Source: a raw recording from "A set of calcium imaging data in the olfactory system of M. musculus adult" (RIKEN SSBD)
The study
In vivo two-photon GCaMP imaging in adult mice of sensory neuron cell bodies, their axon terminals in olfactory bulb glomeruli, and mitral/tufted cells. The collection compares activity during nasal airflow (natural, artificial sniffing or continuous) and during odors at several dilutions.

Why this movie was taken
It is one trial of a series pairing guaiacol 1:1000 or acetophenone 1:100 with periodic or continuous airflow; here, guaiacol with continuous airflow (read from file labels; the odor itself may be pulsed). The cells are mitral/tufted, probably dendrites in glomeruli (inferred); the GCaMP variant is not recorded. Both panels show the same 509 x 24 µm strip, 0.66 µm per pixel. Top: gray fluorescence, fixed contrast, lightly smoothed. Bottom: dF/F against the mean of 47-52 s, 4 µm blur: black no change, red +30%, yellow +80%, white +150% or more, blue -25%, cyan -50%. 207 frames, 0.106 s apart, each the mean of 3 scans, cover 47.0-68.8 s of a 76 s recording. Stimulus times are not recorded; onset near 54 s is inferred from other trials' signals. There is no breathing trace and no motion or bleaching correction; detector offset was not subtracted. It was not chosen for its content and may be uneventful.

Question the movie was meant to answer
Does fluorescence along the strip change around the inferred odor time under continuous airflow, and if so where, when and in which direction?

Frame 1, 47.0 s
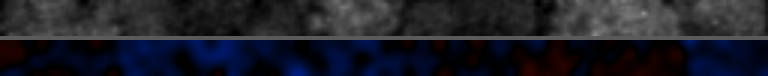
The strip probably cuts through several glomeruli of the olfactory bulb, where mitral and tufted cells spread the tufts of their apical dendrites. In each glomerulus, axons of sensory neurons sharing one odorant receptor release glutamate onto those tufts, while periglomerular and short-axon cells regulate the exchange through GABA and dopamine. Depolarization and spikes admit calcium, which GCaMP reports as brighter fluorescence; inhibition of ongoing firing can dim it. Sensory neurons also respond to the mechanical force of air, so nasal flow can itself drive this circuit. Here a continuous stream should remove the sniff-locked rhythm, and the trial asks which glomeruli guaiacol then excites or suppresses.

The cells are now in their pre-odor state, resting or spontaneously active. Brighter patches some 55 to 85 µm across, the size of mouse glomeruli, are probably labelled dendritic tufts, and the dim stretches between them could be sparser labelling or tissue between glomeruli. Brightness alone reflects indicator level and resting calcium together. Relative to their 47–52 s mean, the broadest bright patch is slightly raised, while much of the neighbouring left half and the far right patch are slightly lowered. These shifts may be spontaneous fluctuation, but noise or slight brain movement could produce them too.

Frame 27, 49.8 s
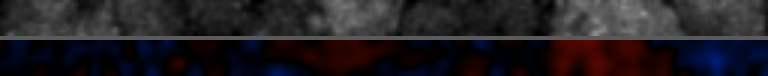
The mitral and tufted cells are still in their pre-odor state, and their calcium signal wavers around baseline without a lasting shift. The middle patch is the most restless: it rises by about 10% near 47.5 s, dips by 5-8% for about half a second near 48.2 s and again near 49.1 s, and ends slightly above its mean. The broadest patch follows a different course and ends raised, while its neighbour at the strip's end has swung both ways and ends lowered.

Some of these swings fill a whole patch and stop near its edge, which fits patches being separate glomeruli and makes independent pixel noise a weaker explanation. In other work, tufts sharing a glomerulus are synchronized by gap junctions, spilled-over glutamate and bursting external tufted cells, so spontaneous shared activity is probable here. No regular rhythm runs through these swings, as expected if continuous airflow removes the sniff-locked drive. Swings this weak and reversible set the background any odor response must exceed.

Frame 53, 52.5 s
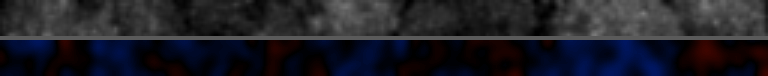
The mitral and tufted cells remain in their pre-odor state, with calcium moving around baseline and no patch settling at a new level. The broadest patch, raised at 49.8 s, is slightly below its mean by 50.2 s, recovers by about 51 s and ends slightly low. The middle patch swings most: about 10% up at 50.2 s, down for about a second, up again by 10% at 51.9 s, then down to about 13% below its mean at 52.3 s before returning near it.

In the left half, a narrow patch is slightly raised at 51.1 s while the tissue on both sides is lowered, and half a second later the signs reverse. Such opposed changes, though barely above noise, support the earlier reading of separate glomeruli whose tufts share local activity, and they make a strip-wide cause, such as laser drift or a common respiratory drive, a weaker explanation. The dips at the end are no larger or longer than such spontaneous swings can be, so they are not evidence of inhibition.

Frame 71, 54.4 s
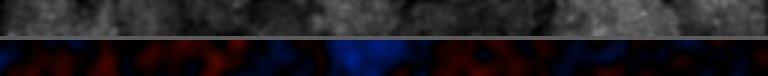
The mitral and tufted cells of several patches probably share a brief weak activation, the clearest change so far. In the broadest patch calcium goes from about 6% below its mean to 13% above it within about 0.3 s, then holds 7-11% up until 53.7 s and returns to baseline at 53.8 s. Its neighbour at the strip's end rises to about 12% at 53.0 s, and much of the left half rises by 5-10% near 53.1 s, while the middle patch does not take part. Shared spontaneous drive or a small change in nasal airflow could produce such a spread. It precedes the inferred odor time, so it is probably not the odor response, unless a trace arrived early.

At 54.1 s much of the strip rises weakly together, dim stretches included, and this is gone by 54.4 s. Such a change could be shared drive, but also laser fluctuation. The middle patch then dips by about 8%, as it has before, so odor-evoked inhibition cannot yet be claimed. No patch has settled at a new level.

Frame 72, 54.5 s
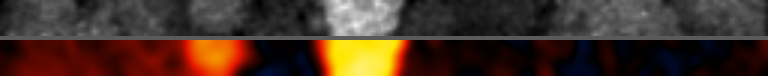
The mitral and tufted cells of two glomeruli are now strongly and abruptly excited, probably the start of the guaiacol response. Within one frame, about 0.1 s, the middle patch goes from below its mean to roughly 90-100% above it, and a dimmer patch about 100 µm away in the left half rises by about half. Both signals fill glomerulus-sized areas with sharp edges, while the tissue between them stays near baseline, so dendrites within each tuft are probably driven together by sensory axons carrying a guaiacol-sensitive receptor.

The size, simultaneity and restriction to a few patches make movement or a spontaneous burst weak explanations, although a pressure step from an odor valve could also excite mechanosensitive axons. The broadest patch, bright at rest, stays near its mean, so resting brightness does not predict responsiveness. The left end and the tissue beside it rise by about 10%, roughly twice the left end's largest earlier swing, so a weaker or later excitation is probably starting there. The middle patch's preceding dip was not lasting inhibition.

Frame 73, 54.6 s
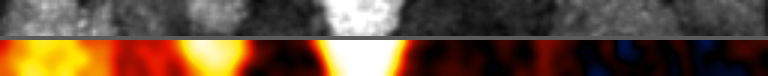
The odor response is spreading to more glomeruli, with the mitral and tufted cells at the left end joining about one frame, or 0.1 s, after the first two. Their calcium signal jumps from slightly raised to about 70–80% above baseline across most of the patch, so the weak elevation at 54.5 s was probably the foot of this response rather than another background swing. The earlier left-half glomerulus about doubles its rise to over 100%, and the middle one reaches at least 150%, the top of the scale.

The later start may reflect sensory neurons whose receptor binds guaiacol less well and so needs more time or odor to drive firing, but a slow, weak start could simply be hidden by noise. Tissue between the two left-half patches rises about 30%, as a weakly driven glomerulus or blurred light might. The gap beside the middle patch stays near baseline, so wide light spread is unlikely. The broadest patch and its neighbour remain unresponsive, with dips too small to show inhibition.

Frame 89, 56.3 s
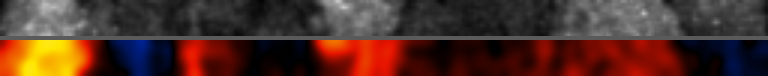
The three odor-driven glomeruli now respond in bouts: after the onset peak near 54.8 s, calcium peaks again near 55.4 and 56.0 s, with troughs near 55.1, 55.7 and 56.3 s. The left-end mitral and tufted cells peak almost equally each time, at about 135%. The left-half responder's peaks shrink from over 100% to about 75%, and the middle one's from at least 150% to about 130%. Receptor affinity, sensory adaptation and GABA from periglomerular cells could each shape these differences. The tissue between the left-half glomeruli rises with each bout, by about 33, 24 and 18%, as weak drive or blurred light would produce.

Bouts about 0.6 s apart match the artificial-sniff period used elsewhere in this series, so guaiacol is probably arriving in pulses although the air is continuous. The broadest patch moves oppositely: it dips by about 5-10% at each bout and is about 16% raised at 56.3 s. A narrow strip along its edge instead rises, to about 15-20%. The far-right patch settles about 5% below its mean. Phasic inhibition or reduced sensory drive could lower these patches. By 56.3 s all three responders have fallen, the middle one to about 30%, which could be a deeper trough or the response ending.

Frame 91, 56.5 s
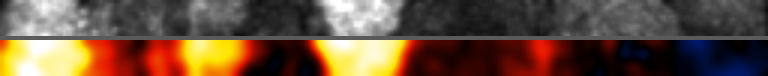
The mitral and tufted cells of all three odor-driven glomeruli are re-excited together, so the fall at 56.3 s was a deeper trough in a continuing response, not its end. Within about 0.2 s the middle glomerulus climbs from about 30% to well above 100%, the other left-half one from roughly 15-25% to about 75%, and the left-end one, which had fallen least, to about 130%.

This is the fourth bout, again about 0.6 s after the last, a rhythm near 1.7 Hz. Repeat guaiacol trials in this series keep the same spacing at nearly the same clock times, so an external pulse of odor is the probable cause. The animal's own breathing or spontaneous bursting of external tufted cells would be unlikely to hold one phase from trial to trial. Focus shift is also unlikely, since no such rhythm was present before the odor.

The broadest patch again moves oppositely, from about 16% above baseline to near it. This fits inhibition or loss of sensory drive timed to each bout.

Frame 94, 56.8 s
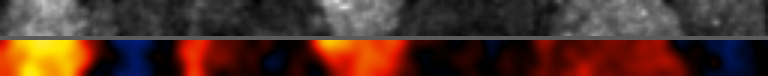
The mitral and tufted cells of the three odor-driven glomeruli are sliding into another shared trough, about 0.6 s after the one at 56.3 s, as odor pulses at that spacing would produce. Calcium holds near its peak for about 0.1 s, then falls quickly: the middle glomerulus drops from above 120% to roughly 40%, and the left end from about 130% to 70%. The left-half responder falls to about 15% except along one edge, where a thin process stays about 35% raised, so neurites there may be separately driven.

Firing probably pauses between excitatory bouts, through weaker sensory drive or GABA feedback, although such a fall is quick for many GCaMPs. The broadest patch meanwhile rises to about 16%. Dim tissue elsewhere hardly changes with this cycle, so a focus or laser change is a weak explanation. Release from inhibition between bouts is a better one, but in other work suppressed mitral and tufted calcium is nearly always accompanied by reduced glutamate input (PMC8059884), so a sensory cause is also possible.

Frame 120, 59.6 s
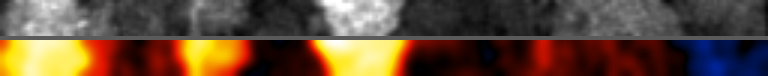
The mitral and tufted cells of the three odor-driven glomeruli are still strongly excited about 5 s after onset, so excitation keeps outweighing adaptation and GABA feedback. Bouts peak near 57.2, 57.8, 58.4, 59.0 and 59.6 s, 0.6 s apart. The middle glomerulus exceeds 100% each time and sinks to about 20-30% between. The left end swings less deeply, but its troughs sink from about 70% to 45%, so its sustained component is fading, as adaptation or growing inhibition would produce. The thin process in the left-half responder again stays raised while the rest falls to about 10%.

The broadest patch keeps its opposite course, about 20-25% up in each trough and 2-10% up at each peak, so its average now lies above its pre-odor level. Phasic inhibition on a rising tonic drive could produce this. The narrow strip along its edge follows the responders instead, staying 10-20% raised, so neighbouring neurites behave oppositely and a shared focus shift is unlikely. The far-right patch stays roughly 5-8% below its mean through both phases, which fits weak odor-linked suppression, although slow drift in depth remains possible.

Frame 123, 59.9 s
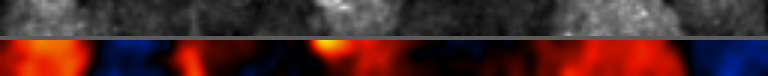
The mitral and tufted cells of all three odor-driven glomeruli lose much of their calcium signal together within about 0.3 s. The left end falls from about 110% to about 40%, its lowest since the response began, and most of the middle patch from well above 100% to about 20%. Sensory drive may be pausing between odor pulses or ending with the odor; earlier troughs like this recovered, so this one cannot yet be called the offset.

The fall is uneven within glomeruli. One corner of the middle patch stays up to about 70%, and the thin process in the left-half responder near 30-40%, perhaps because these neurites are separately driven or clear calcium more slowly.

The broadest patch stays at 8-9% while the responders begin falling, then climbs to 16% and 26% over the last two frames. That lag of about 0.1 s fits release from phasic inhibition, or a return of its own sensory drive. The far-right patch stays nearly 10% below its mean, still consistent with weak suppression.

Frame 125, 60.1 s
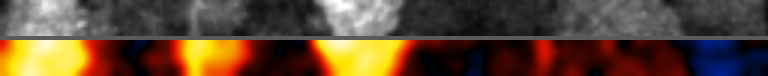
The mitral and tufted cells of all three odor-driven glomeruli are excited again, so the fall at 59.9 s was another trough and not the odor's offset. This comes about 0.6 s after the 59.6 s peak, in keeping with the rhythm near 1.7 Hz, and is the tenth bout.

The recovery is staggered. The left end reaches about 70% and the left-half responder's thin process about 50% while most of the middle glomerulus stays near 30%; one frame later the middle one jumps to about 95%. At odor onset the middle one led and the left end lagged, but bouts since about 57.5 s have all shown this reversed order. A fixed delay set by receptor affinity therefore does not explain the timing; adaptation or inhibition that builds up over successive odor pulses, and delays the middle tuft most, is a better candidate.

The broadest patch is already dimming before the middle one rises, then falls to about 8%. The narrow strip along its edge rises with the responders. Both are hard to explain by one rigid focus shift. The far-right patch stays slightly below its mean.

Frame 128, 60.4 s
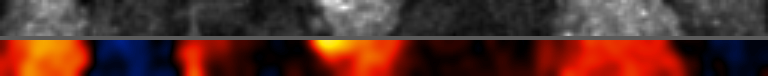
The mitral and tufted cells of the three odor-driven glomeruli head into another shared trough, following the 59.9 s one at the same spacing of about 0.6 s, so the rhythm persists about 6 s into the response. Calcium holds near its peak until 60.2 s. The left-half responder then roughly halves by 60.3 s, with the larger falls in the left end (to about 50%) and most of the middle glomerulus (to about 40%) a frame later. The same corner of the middle patch and the thin process again stay highest, so these neurites probably have their own drive or slower calcium clearance.

The broadest patch starts brightening at 60.3 s as the responders fall, from about 6% to 30%, its highest yet. The far-right patch also recovers, from about 7% below its mean to near baseline. Its dimming is therefore at least partly tied to the responders' activity. Release from inhibition as the bout ends would explain both rises, and a shared recovery of sensory drive would too.

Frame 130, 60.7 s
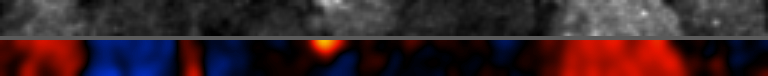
The mitral and tufted cells of the three odor-driven glomeruli fall further instead of starting another bout, although the 0.6 s spacing predicted that a rise would begin by about 60.6 s. Most of the middle glomerulus returns to baseline for the first time since the response began, and the left end sinks to about 15%, far below its 59.9 s trough. Sensory drive has probably weakened or paused, and this could be the end of the odor pulses, but a late or skipped bout remains possible.

Calcium lingers in the middle patch's corner, at about 40-50%, and weakly in the thin process, again suggesting separate drive or slower clearance there.

The broadest patch stays about 25% raised without dipping, while tissue beside the thin process on both sides falls to roughly 5-10% below its mean. The broadest patch's cycle thus stops with the responders', as expected if it had been suppressed once per bout. The far-right patch is back at its mean, which also fits release from suppression.

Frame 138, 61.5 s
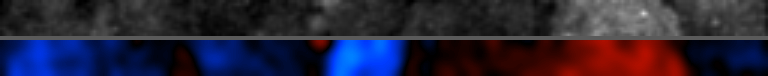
The mitral and tufted cells of the odor-driven glomeruli pass from excitation into suppression, probably because the guaiacol has ended. The middle patch crosses its mean by 60.8 s and sinks steadily to about 28% below it, far beyond its pre-odor dips, while the left end follows from about 60.9 s to roughly 16% below. Falling below baseline implies loss of ongoing firing as well as odor drive. GABA feedback, afterhyperpolarization and silenced sensory axons after the odor are all candidates.

The bouts expected near 60.8 and 61.4 s are both missing, so a merely late bout is now unlikely; the response consisted of ten bouts. The middle patch's corner decays slowly, to about 10% by 61.5 s, which suits slow calcium clearance or a late drive.

The broadest patch stops cycling and fades from about 26% to 18%, and does not fall with the suppressed patches. A shared shift in depth or laser power therefore explains the suppression poorly. The stop of both rhythms together fits their having one external cause, the odor pulses.

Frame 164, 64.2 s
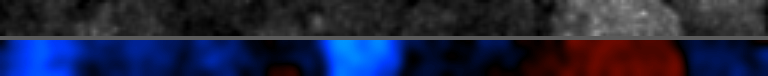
The mitral and tufted cells of the middle and left-end glomeruli settle into sustained suppression after the guaiacol response. The middle patch stays roughly 28-33% below its mean and the left end deepens from about 16 to 23% below, with no bout from 61.5 to 64.2 s, so the odor has almost certainly ended. The left-half responder is also slightly low, by about 5-10%. The middle patch has become almost as dim as the tissue around it, so part of its resting brightness probably reported ongoing firing that has now stopped.

Slow clearance of odor-evoked calcium cannot produce a dip. Prolonged GABA inhibition or sensory axons silenced after the odor could hold it for seconds; in other work suppressed mitral and tufted calcium usually comes with reduced glutamate input (PMC8059884), which favors the axons. The residual signals in the thin process and the middle patch's corner have gone by about 62 s.

The broadest patch wavers between about 12 and 25% above baseline and ends near 11%, while the suppressed patches hardly change. That further weakens a shared focus shift as their explanation.

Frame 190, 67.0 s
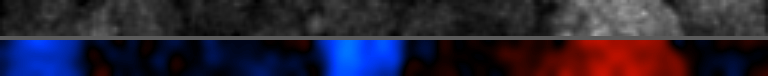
The mitral and tufted cells of the middle and left-end glomeruli remain suppressed, about 6 s after their calcium fell below baseline, but the suppression begins to ease. The middle patch moves from about 31% to 26% below its mean and the left end from about 23% to 18%, mostly after 66 s; this is small but larger than their flicker. Whatever withholds their firing, GABA or silent sensory axons, is probably starting to release it. The left-half responder, about 10% low at 64.2 s, returns close to its mean.

At 66.6 s the broadest patch rises to about 25% and much of the remaining strip rises weakly, then mostly settles by 67.0 s. Weak shared drive or laser fluctuation could cause this, but the two suppressed patches barely join in.

The broadest patch's fade at 64.2 s was not a lasting decline: it wavers between about 10% and 27% and ends near 20%. Altered tonic activity, perhaps disinhibition, could sustain this, but slow depth drift remains possible.

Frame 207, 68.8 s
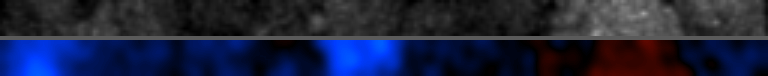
The mitral and tufted cells of the middle and left-end glomeruli are still suppressed at the end of the movie, about 8 s after their calcium fell below baseline and longer than the roughly 6 s of excitation, but they have partly recovered. The middle patch lies mostly 20-27% below its mean, rising briefly to about 15% below at 67.8 s and ending near 24%. The left end eases to about 14% below at 68.3 s and ends near 20%. The brief rise in the middle resembles its spontaneous swings before the odor, so ongoing activity may be resuming there. Such persistence probably needs lasting GABA inhibition or silent sensory axons, with slow depth drift a weaker alternative. Uniform bleaching would not single out these patches.

The broadest patch wavers, then fades to about 6% above its mean, its lowest since the response ended. Its fading while suppression persists suggests that the two have separate causes. Neighbouring tissue rises weakly at 68.2 s and settles by 68.8 s, within spontaneous swings. Full recovery, if it comes, lies beyond this movie.

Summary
Sensory axons sharing one odorant receptor excite mitral and tufted cell tufts within a glomerulus, while local GABA and dopamine cells restrain them. Calcium entry brightens GCaMP. From 47 to 54.4 s the tufts showed only weak, irregular fluctuations, including a weak rise shared by several patches from 52.8 to 53.7 s. At 54.5 s the middle and left-half glomeruli were abruptly excited, and the left-end one followed strongly about 0.1 s later. Calcium reached at least 150% above baseline in the middle tuft, about 140% in the left-end one and over 100% in the left-half one. Excitation lasted about 6 s as ten bouts 0.6 s apart (1.7 Hz), probably ten odor pulses carried in continuous air. The peaks shrank over time, and the middle tuft, first at onset, came to rise about 0.1 s after the left-end one. The broadest patch dipped with each bout. The responses collapsed by 60.7 s, probably as guaiacol ended. The middle and left-end tufts then fell below baseline, consistent with lost ongoing firing, and had only partly recovered at 68.8 s. The left-half responder dipped slightly and was close to its mean by 67 s.

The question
Yes: fluorescence changes clearly in place, time and direction. It rises in three glomerulus-sized patches: two at 54.5 s, the third mostly at 54.6 s. All pulse every 0.6 s until about 60.2 s and are mostly near baseline by 60.7 s, except for the left end and the middle patch's corner. The middle and left-end patches then drop to about 30% and 20% below baseline by 62-64 s and ease to about 22% and 16% at the end. The broadest patch shows no strong onset response but dips at each bout from a slowly rising level, up to 30% at 60.4 s, and the far-right patch falls by 5-9%. A repeat trial gives the same pattern at the same times, and acetophenone strongly excites the broadest patch in this strip, so movement, chance or an air step alone are poor explanations. Attribution to guaiacol remains an inference without stimulus times or an air-only control. Unsubtracted detector offset makes percentages approximate.

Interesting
1. Responders pulse every 0.6 s under continuous airflow, at nearly the same clock times in repeat trials and at the sniff period of the periodic trials. No such rhythm precedes the odor. Pulsed odor delivery is the probable cause, and I am confident of the rhythm. Logging the valve and breathing would settle it.

2. The broadest patch dips as the others rise. In periodic-airflow trials it follows the air cycle before odor, so it is sensitive to airflow. Lateral inhibition, presynaptic inhibition or a small airflow change with each pulse could cause the dips. Strong lateral inhibition is scarce in other work (PMC6367436), and suppression usually accompanies reduced glutamate input (PMC8059884). I am confident of the opposite phase, not of its mechanism. Air-only pulses, a glutamate sensor and local GABA blockade would test it.

3. Two glomeruli stay suppressed for about 8 s, outlasting their excitation. Prolonged GABA inhibition or silenced sensory axons could do this. Repeat trials show it too, so depth drift is unlikely. Imaging axon terminals alongside tufts would separate the causes.

4. A thin process in the left-half glomerulus and a corner of the middle one stay bright between bouts, also in a repeat trial. These neurites may belong to cells with separate drive or slower calcium clearance; sparse labelling would identify them.

